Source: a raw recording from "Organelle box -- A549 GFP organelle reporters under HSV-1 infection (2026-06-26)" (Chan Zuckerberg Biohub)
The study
Live A549 human lung adenocarcinoma cells, each well carrying one GFP-tagged marker, were filmed uninfected or after adding mCherry-tagged herpes simplex virus 1 (HSV-1) at MOI 3, on a spinning-disk confocal.

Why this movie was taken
It is one field of well B5 (virus added) from a systematic collection; 32 virus-treated fields (wells B5, C5) and 9 uninfected fields (well A5) were filmed with this marker. Nobody chose it for its content, and it may be uneventful. Top left: GFP-tagged G3BP1, a stress granule marker, as a maximum projection that may not span the cells' whole depth. Top right: label-free phase, one plane. Bottom left: the virus's mCherry, which fills infected cells, one plane. Bottom right: Hoechst (DNA), one plane. Seven frames, at 0, 3, 6, 9, 12, 15 and 18 h after virus addition; 0.352 µm per pixel. Fluorescence is reduced in size and shown with fixed contrast and gamma 0.7; the brightest parts can saturate. Bleaching, drift and focus are uncorrected. Cells can move, divide or detach unseen between frames, and fields of one well may overlap.

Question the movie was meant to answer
Do the G3BP1 signal, cell shape, DNA stain and viral mCherry change over 18 h after virus addition, and if so when and in which cells?

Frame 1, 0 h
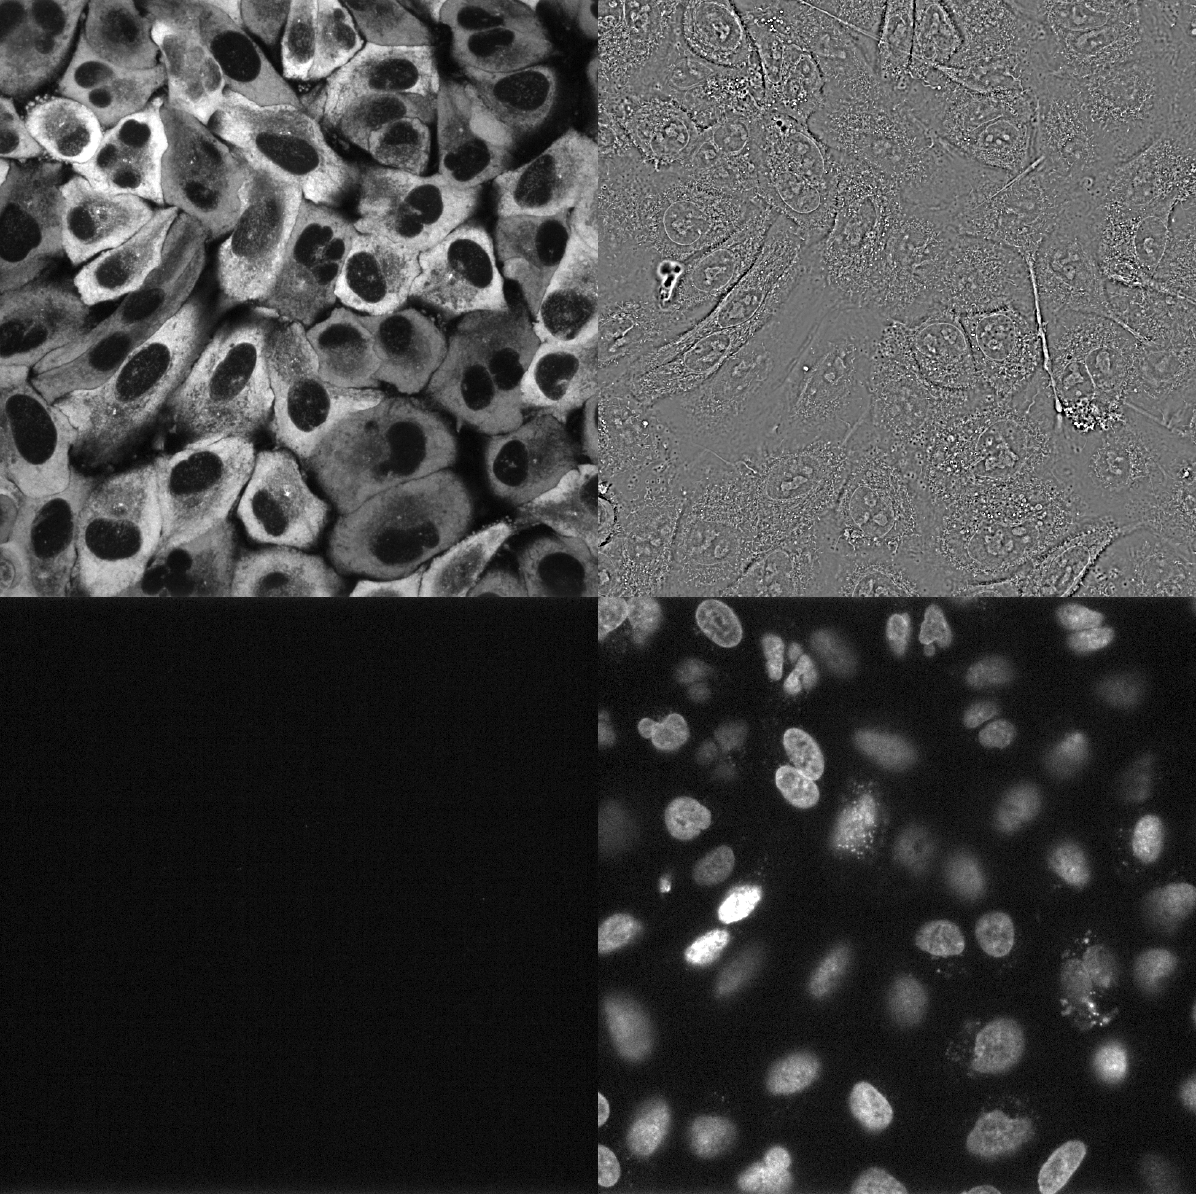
These A549 lung cells form a nearly confluent, unstressed epithelial sheet, and no infection is detectable yet. G3BP1 is an RNA-binding protein that normally stays dispersed in the cytoplasm. When translation initiation stalls, for example after PKR senses double-stranded RNA and phosphorylates eIF2α, mRNAs released from polysomes bind G3BP1 and condense with it into stress granules. In other work, HSV-1 counters this through ICP34.5, Us11 and the vhs RNase, so infection need not produce lasting granules. The experiment asks whether this balance tips, and whether any change follows viral mCherry in the same cells.

For now, G3BP1 fills the cytoplasm smoothly and is excluded from the nuclei, as expected of cells that are translating actively. A few cells hold small bright specks, too sparse to call a stress response. Brightness varies between neighbours, probably from unequal expression of the tagged protein and differences in cell thickness. The cells lie flat with distinct nucleoli, and mCherry is at background, as expected before viral genes are expressed. Several nuclei are lobed or multipart, and two neighbouring nuclei stain unusually brightly with Hoechst, perhaps recent sisters or condensed chromatin. Because these features precede infection, they cannot later be credited to the virus. Hoechst specks outside some nuclei could be dye in vesicles or DNA debris.

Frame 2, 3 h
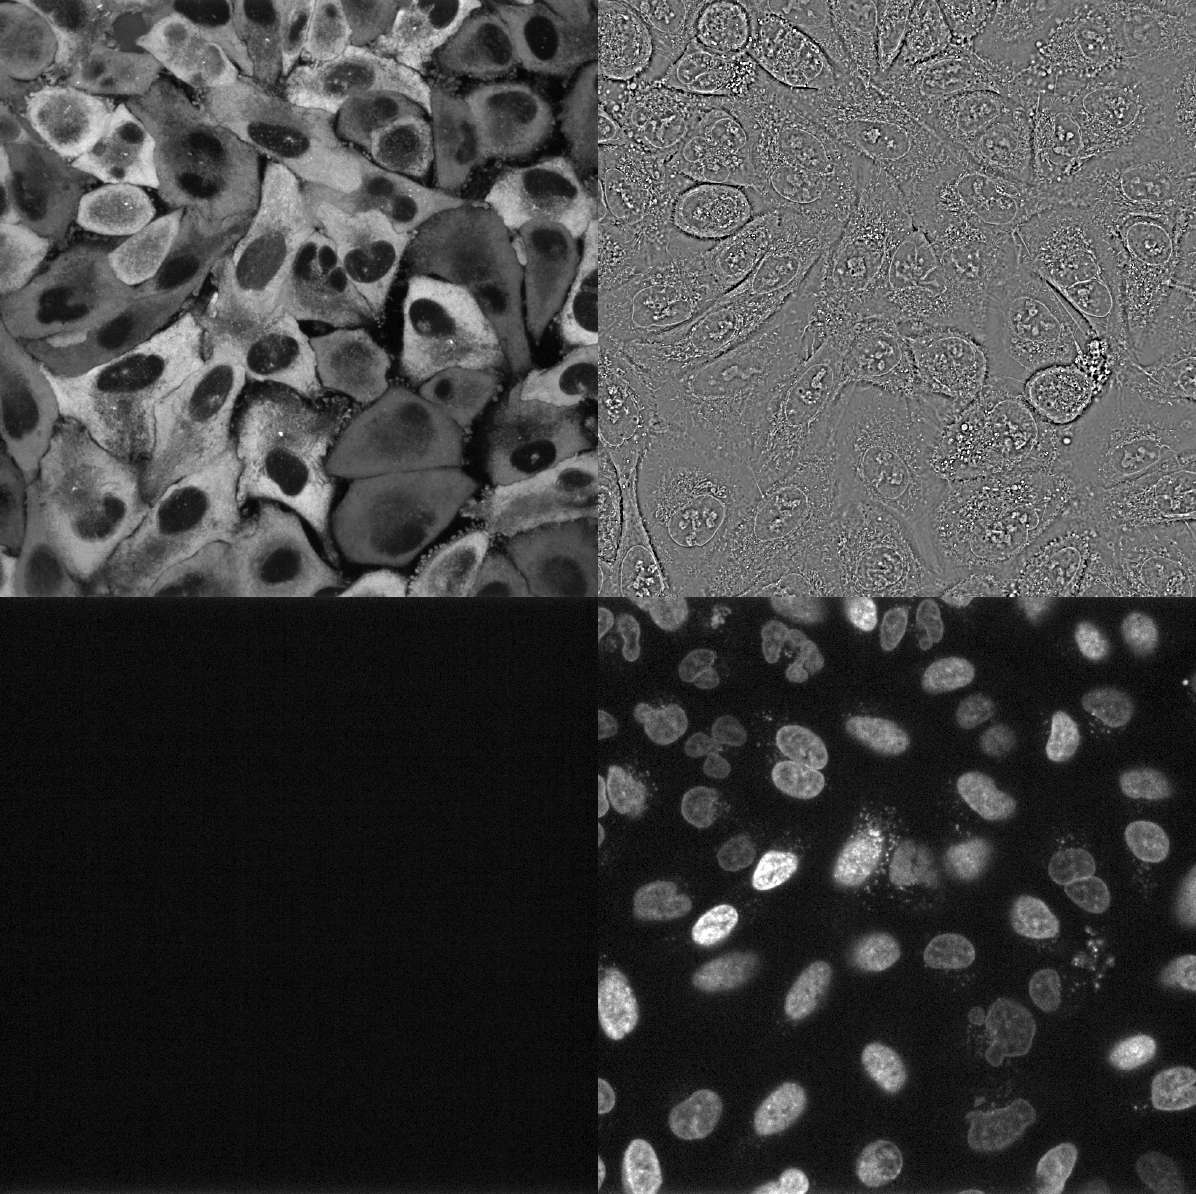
G3BP1 remains dispersed through the cytoplasm, so the cells have mounted no visible stress granule response by 3 h. The few bright specks are no more widespread than before. Viral mCherry is still at background. In other work, HSV-1 can enter and begin immediate-early expression within this time, so early infection is possible but cannot be seen here.

The sheet itself is remodelling. Cells shift and reshape, and a few have drawn into compact, sharply outlined forms with G3BP1 haze over their nuclei, probably cytoplasm above the nucleus as the cell thickens rather than nuclear import. Small G3BP1-containing beads line the margins at gaps, probably blebs or retraction-fibre tips left as edges pull back. Two uninfected fields stay flat and spread into open space over the same three hours, so virus or its inoculum is the likelier cause, although those cells began sparser and sit in another well.

The two Hoechst-bright nuclei have moved apart but keep their oval shape inside spread cells, which argues against the chromatin condensation of dying cells.

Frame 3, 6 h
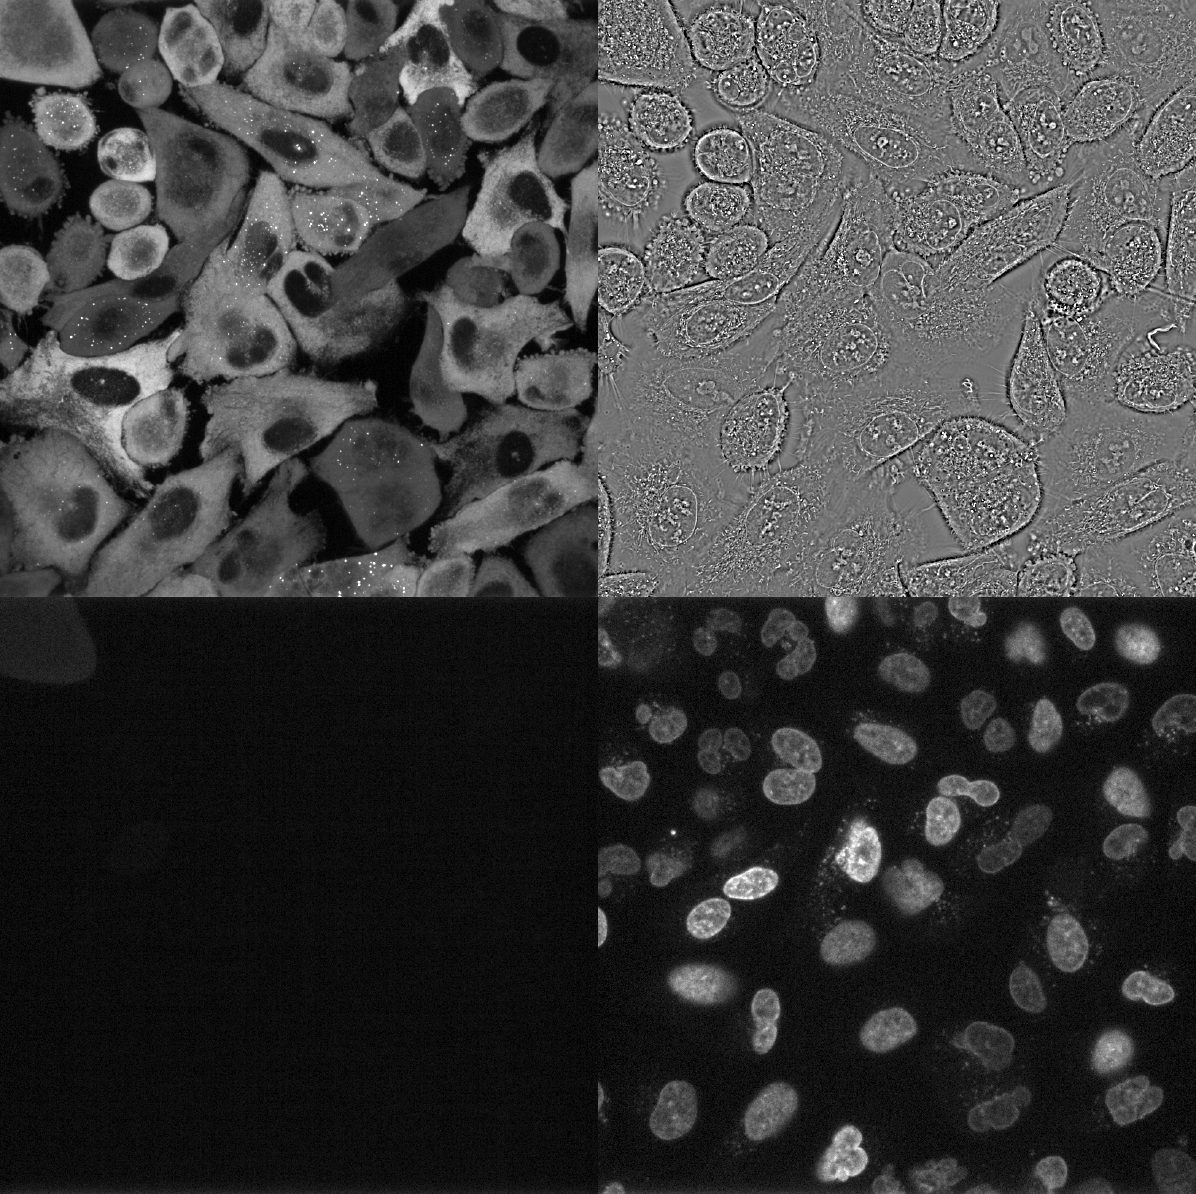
A subset of cells has now condensed G3BP1 into many small cytoplasmic granules, the first clear response in this field. About eight to ten cells, including a cluster near the centre and one at the lower edge, carry scattered bright puncta that were absent or sparse at 3 h, while neighbours remain smooth. Two uninfected fields show no such rise. Probably dsRNA sensing through PKR has stalled translation in these cells. Small, uniform puncta could also be RNase L-dependent G3BP1 bodies, which A549 cells form after dsRNA transfection [PMC7008361]; G3BP1 alone cannot separate them.

Viral mCherry appears in one large cell at the upper left corner, and barely above background in a compact cell nearby. Neither has obvious granules, which fits viral suppression, but two cells prove little. Granule-bearing cells may be infected below detection, abortively infected, or stressed otherwise.

The first nuclear changes precede detectable mCherry. Most nuclei remain evenly stained, but in a few, including a compact cell at the upper right and its neighbour, Hoechst thins inside a brighter rim, probably young replication compartments.

The sheet has loosened: gaps widen and several cells on the left round up with beaded margins. Most of these lack detectable mCherry.

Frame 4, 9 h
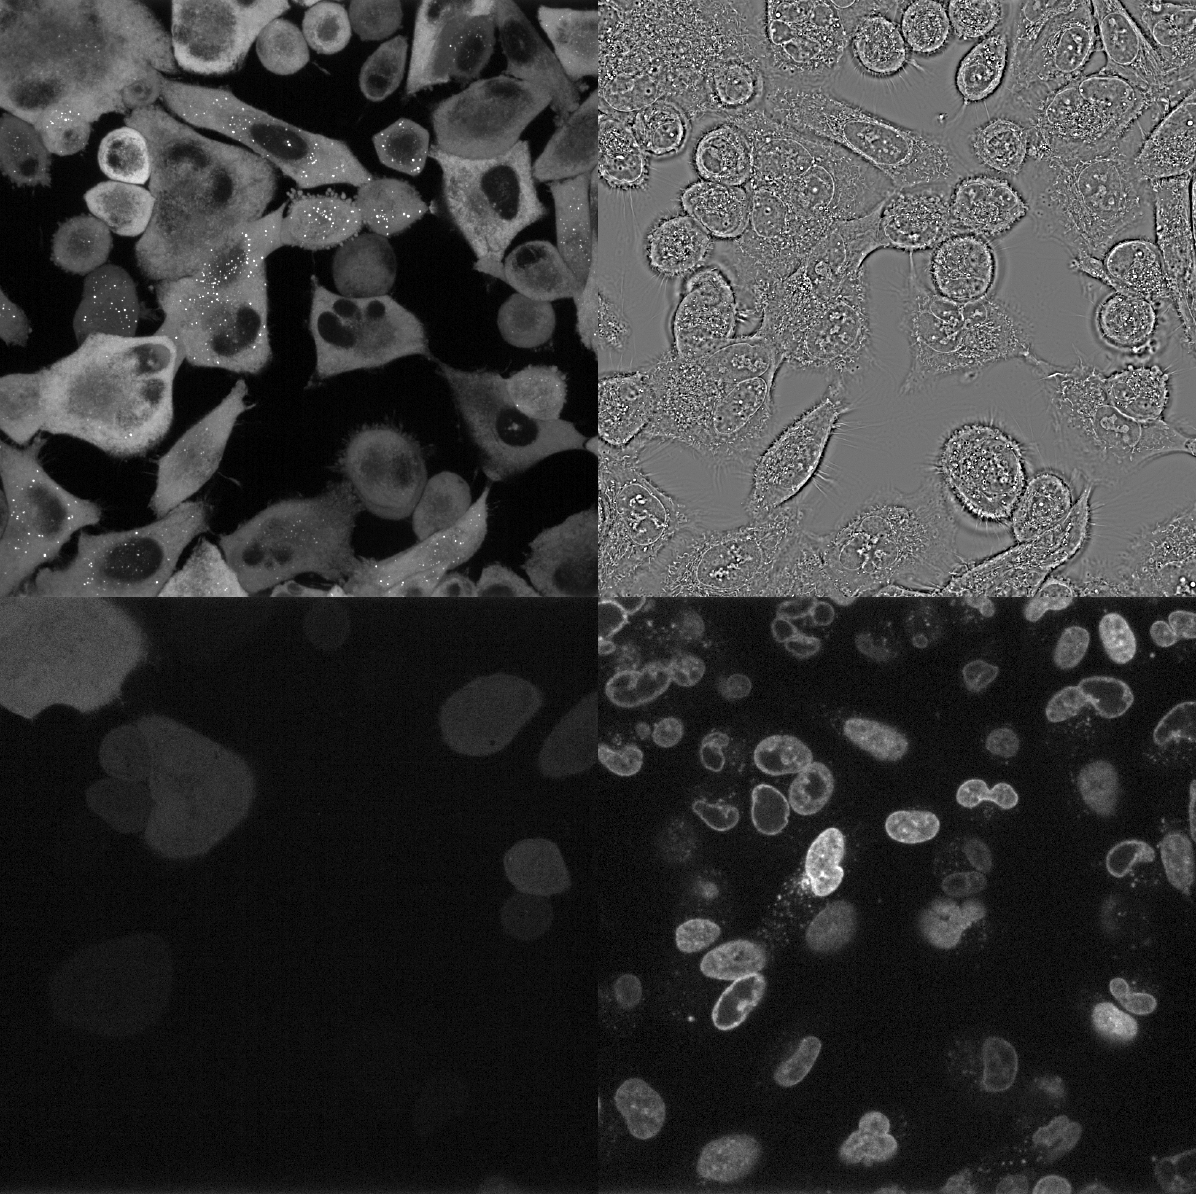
HSV-1 is now expressing its genes in about ten cells, and infected cells appear to be fusing with neighbours. At 6 h a binucleate cell left of centre lay beside three compact, G3BP1-bright cells. Now one of these is gone, probably the faintly mCherry-positive one, and the large cell has gained both mCherry and a third nucleus, the most hollowed of the three. A spread cell at the lower left has likewise taken in a compact neighbour: one cytoplasm holds a filled and a rimmed nucleus. At the upper right a granule-bearing cell has joined a smooth one with a hollow nucleus, and the product is mCherry-positive and smooth, so granules can disperse on mixing. Surface viral glycoproteins mediate such fusion in other work [PMC8472851]; the fusions themselves fell between frames.

The brightest mCherry cells have almost no G3BP1 granules, while granule-rich central cells stay at mCherry background and granules spread to flat cells along the lower edge. Either productive infection blocks granules, or granule-forming cells restrict viral expression.

About a third of nuclei, including most in mCherry-positive cells, show a Hoechst rim around a dim interior, fitting replication compartments that push host chromatin outward [PMC6832731]. The sheet has opened into wide gaps as cells retract and round up, some without detectable mCherry.

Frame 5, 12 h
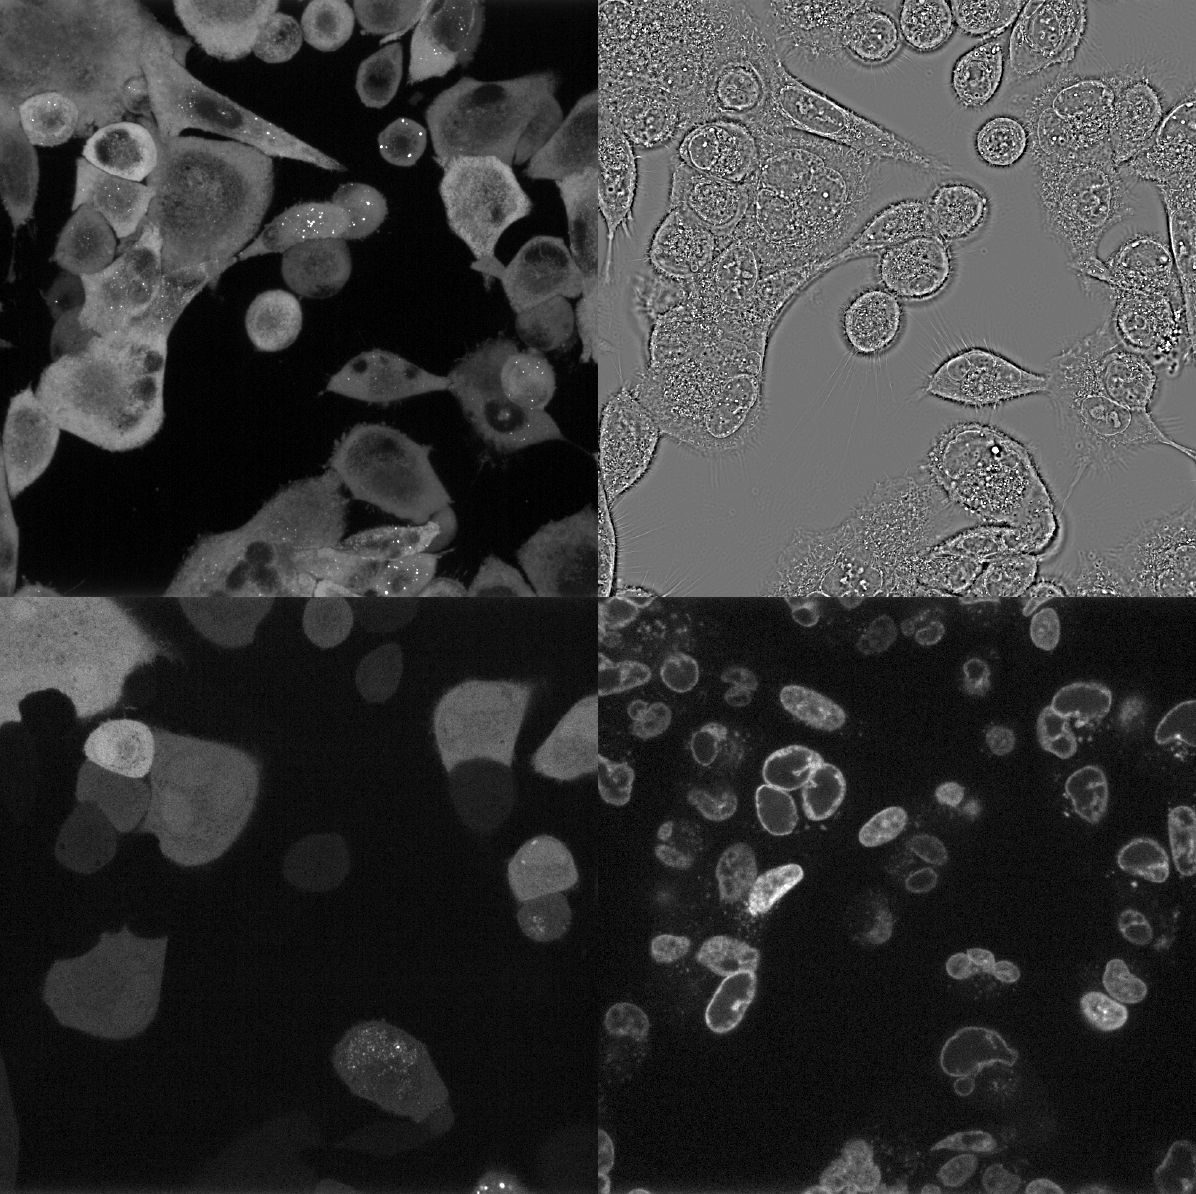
Viral gene expression is now climbing steeply. mCherry has strengthened in nearly every cell positive at 9 h, most of all in a rounded cell beside the large central-left cell, and has spread to more cells. The big lower-central cell, barely above background before, is now clearly positive and its nucleus has become a Hoechst rim around a dim interior, again fitting replication compartments. Small mCherry specks lie mostly inside that rim, and similar specks sit in the nuclei of two cells at the right. They are probably nuclear viral assemblies or aggregates holding mCherry; tagged HSV-1 capsid protein VP26 forms such bodies in other work [PMC3432071], but this reporter's design is not given.

G3BP1 granules have thinned in the elongated upper cell and the granule-rich central cell, though neither shows clear mCherry, so disassembly need not require strong viral expression. The granule-bearing pair and a small round cell keep theirs at mCherry background. Some granular lower-left cells have left view, so fewer granules does not simply mean recovery.

Cells continue retracting into clumps. The granular central cell now abuts the multinucleate infected cell, but mCherry stops sharply between them, arguing against fusion of this pair.

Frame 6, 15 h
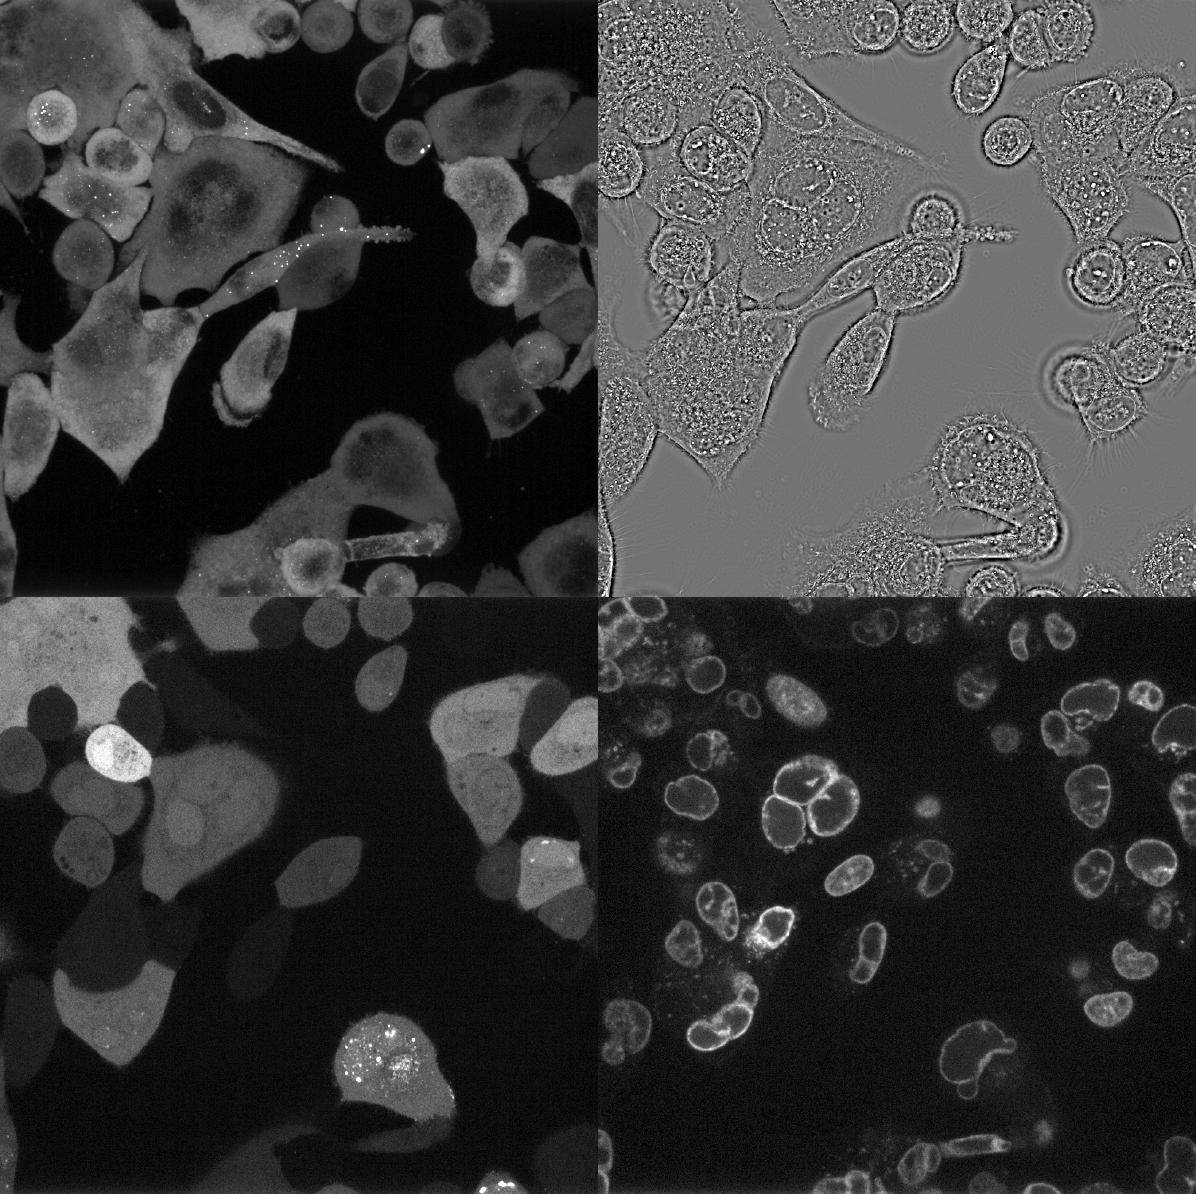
HSV-1 gene expression is now reaching cells that had earlier condensed G3BP1. The formerly granule-rich central cell, now nearly smooth, shows faint mCherry, and the elongated upper cell is barely above background. Its few remaining puncta and this late onset fit granules delaying viral expression, or the virus dissolving them as it gains ground. The Hoechst-bright nucleus beside the central cell has changed from filled to a rim around a dim interior, probably from replication compartments.

The separation is not strict, though: a weakly mCherry-positive cell beside the brightest rounded cell has gained a few G3BP1 puncta. The stretched granular cell of the central pair still lacks mCherry, while its positive neighbour stays smooth.

mCherry nears saturation in that rounded cell. Specks in the lower-central cell have grown into large clumps, most still inside the Hoechst rim with another cluster in the cytoplasm beside the nuclear indentation, so viral material is probably accumulating at both sites. Two round central cells have re-elongated, one with a ruffled edge, so rounding is reversible and not simply death. The sharp mCherry step beside the multinucleate cell persists, again arguing against fusion of that pair.

